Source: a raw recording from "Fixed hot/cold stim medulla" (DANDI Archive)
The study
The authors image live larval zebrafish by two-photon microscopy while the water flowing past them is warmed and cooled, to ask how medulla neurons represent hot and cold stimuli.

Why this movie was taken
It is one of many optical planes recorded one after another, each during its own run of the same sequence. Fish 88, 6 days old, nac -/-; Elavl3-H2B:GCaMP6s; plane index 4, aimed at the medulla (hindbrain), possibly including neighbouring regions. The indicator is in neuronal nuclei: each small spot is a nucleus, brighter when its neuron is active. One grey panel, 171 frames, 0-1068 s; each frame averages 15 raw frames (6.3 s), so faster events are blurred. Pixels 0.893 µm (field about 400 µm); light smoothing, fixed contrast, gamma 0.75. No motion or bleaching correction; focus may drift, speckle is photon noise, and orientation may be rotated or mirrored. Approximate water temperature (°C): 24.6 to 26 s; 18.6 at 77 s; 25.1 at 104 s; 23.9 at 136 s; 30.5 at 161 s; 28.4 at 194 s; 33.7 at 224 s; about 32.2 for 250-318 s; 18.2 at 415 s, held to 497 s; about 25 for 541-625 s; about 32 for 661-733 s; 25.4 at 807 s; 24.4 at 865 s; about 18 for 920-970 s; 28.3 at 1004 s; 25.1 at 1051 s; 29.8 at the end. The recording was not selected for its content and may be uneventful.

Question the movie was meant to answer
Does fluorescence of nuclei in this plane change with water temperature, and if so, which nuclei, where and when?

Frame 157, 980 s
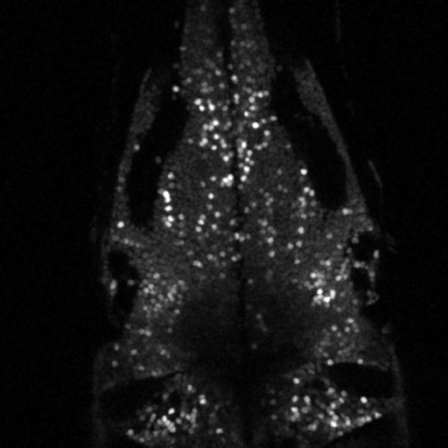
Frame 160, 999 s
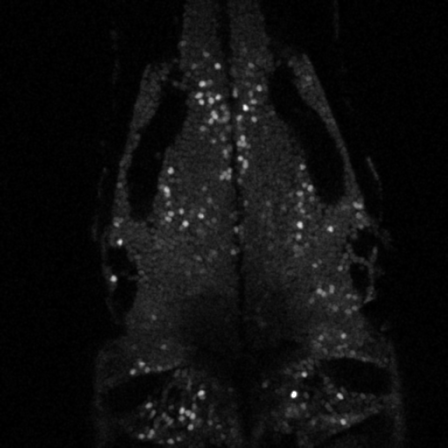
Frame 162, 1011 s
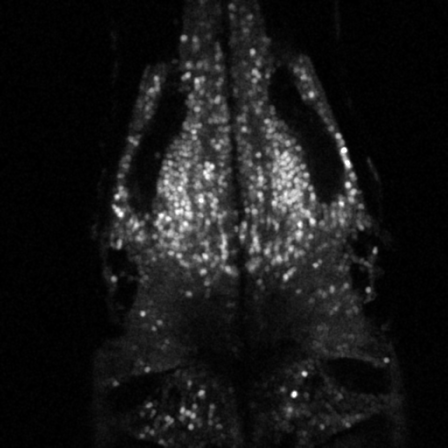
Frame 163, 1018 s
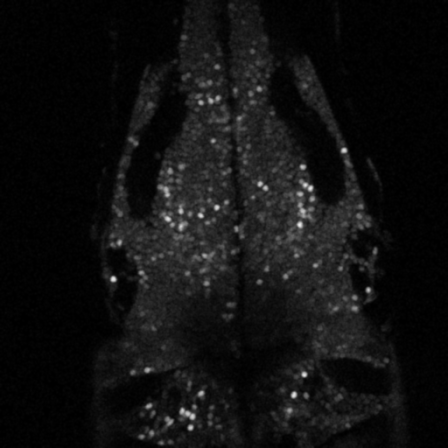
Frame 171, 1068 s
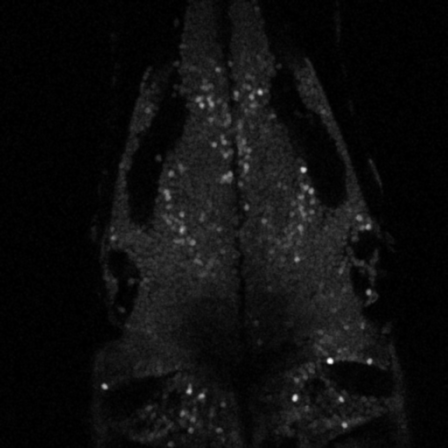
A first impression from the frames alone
Near-synchronous mass firing of otherwise silent medulla neurons, with an abrupt rostral boundary, after the fastest warming. At 999 s almost all of these nuclei are dim. At 1005 s a dense granular population rises, mainly in the lateral half of each side. At 1011 s it is very bright and has spread to paramedian cells, and by 1018 s it is nearly gone. Most participating nuclei are background cells that were dim in the cold and warm epochs, so this looks like a separate ensemble. It stops at a transverse limit where the rostral hindbrain stays dark, which suggests a compartment or a common input. A struggle or escape triggered by rapid warming from cold is a plausible guess. A seizure-like discharge or a gated motor or arousal input is also possible.

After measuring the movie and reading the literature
Hindbrain neurons fire together after fast warming
As cold water was warmed quickly, most of the visible nerve cells in the back part of a baby zebrafish's hindbrain lit up together for about ten seconds, and similar bursts appeared in one other recording of this fish and in a second fish, mostly during warming; whether the fish was struggling or reacting to the warming itself was not recorded.

The movement that would explain this event was never recorded, and the one proxy available came out negative. What follows separates what is seen from that.

Seen: at about 1005-1011 s, at the end of the fastest warming of the run, the caudal medulla of fish 88 lit up on both sides. Of 229 nuclei detected there, 191 more than doubled; their median went from 0.09 to 4.74 times baseline and back to 0.17 within four frames. With nuclei chosen independently of the event, over a wider area, 114 of 352 were newly active. The rostral hindbrain stayed dark, though its resting brightness was similar. Recruited cells sit at the same places as dim nuclei just before and after, so a focus jump is unlikely. Averaging 15 raw frames hides onset order and fast movement but cannot create a bounded event; a single plane hides depth.

The first reading goes too far in two places. 42% of these cells averaged above threshold in a cold or hot epoch, so they are not otherwise silent, although the overall pattern resembles neither. No lateral-to-medial spread was measurable.

Similar events occur in 2 of 5 other movies: plane 8 of this fish (frames 86-87 and 161) and fish 95 (frames 100-101 and 160-161). Planes 6 and 16 have none of that size. Of five event clusters in three recordings, four lie in a warming out of 18 C water (p 0.002; 0.015 without the main movie). Yet 11 of 15 such warmings have no event. Warming from cold therefore seems to raise the chance of the event without dictating it. The threshold matters: coincidence at frames 160-162 gives p from 0.002 to 0.07.

Cause is inferred. A struggle or escape-like motor event (about 55%) fits the all-or-none, brief, bilateral and repeatable pattern: graded maps repeat within fish 95 (r 0.72) and plane 8 (r 0.68). Against it, stretching of nuclei was not significant outside the recruited region, and in fish 95 the shared set of cells is about what location alone predicts (69 against 62.7). A direct warming signal (about 25%) or arousal without movement remains open. A seizure is unlikely; the whole-field event of fish 62 looks quite different.

Hindbrain cells recruited only in powerful escape or struggle movements are known (PMC6449084), and struggles are known in head-fixed larvae carrying this indicator (PMC12393609). No source paper was found. What is left as new is the association with warming out of cold in three recordings of two fish. Tail recording with varied warming speeds, and the unaveraged frames, would decide it.

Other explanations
1. Direct response to fast warming out of cold (thermal alarm or rebound), about 25%. For: 4 of 5 clusters in such warmings; 3 of 5 movies at the fastest one. Against: absent in 11 of 15 such warmings, including 0 of 5 at 77-104 s (about 0.24 C/s); one cluster at 25 C at most as warming began. Plane depth differs between movies, so absence in planes 6 and 16 is weak evidence.
2. Arousal or neuromodulatory event without movement, about 14%. Not separable here.
3. Seizure-like discharge, about 3%. Fish 62 shows a whole-field event (94% of tissue at frame 68, fading over roughly ten frames, no boundary); the main event is bounded and brief.
4. Axial excursion, about 2%. Nuclei match before and after and the rostral half stays dark; slow drift in the axis cannot be measured in one plane, and frame-pattern correlation falls at 161-162 (0.43 and 0.62 with the previous frame), where new bright cells dominate.
5. Display, shading or splicing, <1%.

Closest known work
Nearest, passages read: PMC6449084. Early-born hindbrain V2a descending neurons are recruited only in stimulus-elicited crude, powerful movements (escape, struggle). Same: hindbrain cells active in rare strong episodes. Differs: one cell class, electrical or mechanical stimuli, motor output recorded.
PMC6134141 (passages read): swim-locked hindbrain cells over several rhombomeres; struggles excluded; optomotor stimulus.
PMC10545542 (passages read): medullary V2a cells in forward swimming; stimulation can evoke struggle-like episodes; no thermal stimulus.
PMC12393609 (passages read): H2B-GCaMP6s two-photon imaging with tail tracking, struggle events in head-fixed larvae, motor-associated hindbrain groups; no thermal ramps in the passages read.
PMC12265949 (abstract only): norepinephrine and astroglia in futility-induced transitions; bears on the arousal rival.
Left as new: occurrence of such a bounded event with warming out of cold, in 3 recordings of 2 fish.

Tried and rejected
Axial excursion: not supported. Shading as cause of the boundary: rejected. Seizure: no match to the fish 62 event. Lateral-first onset: not supported. Motion blur: positive over whole tissue, negative in the rostral half, so not used as proof. The p of 0.00005 in a check included the movie that suggested the window and was discarded. Without it, 2 of 4 other movies have an event at frames 160-162 (p 0.002 at threshold 0.15; 0.016 at 0.10; 0.011 at 0.12; 0.063 at 0.08; 0.07 at 0.20). My first reading, that events in other movies show independence from warming, was wrong: plane 8 frames 86-87 are also in a warming from cold.

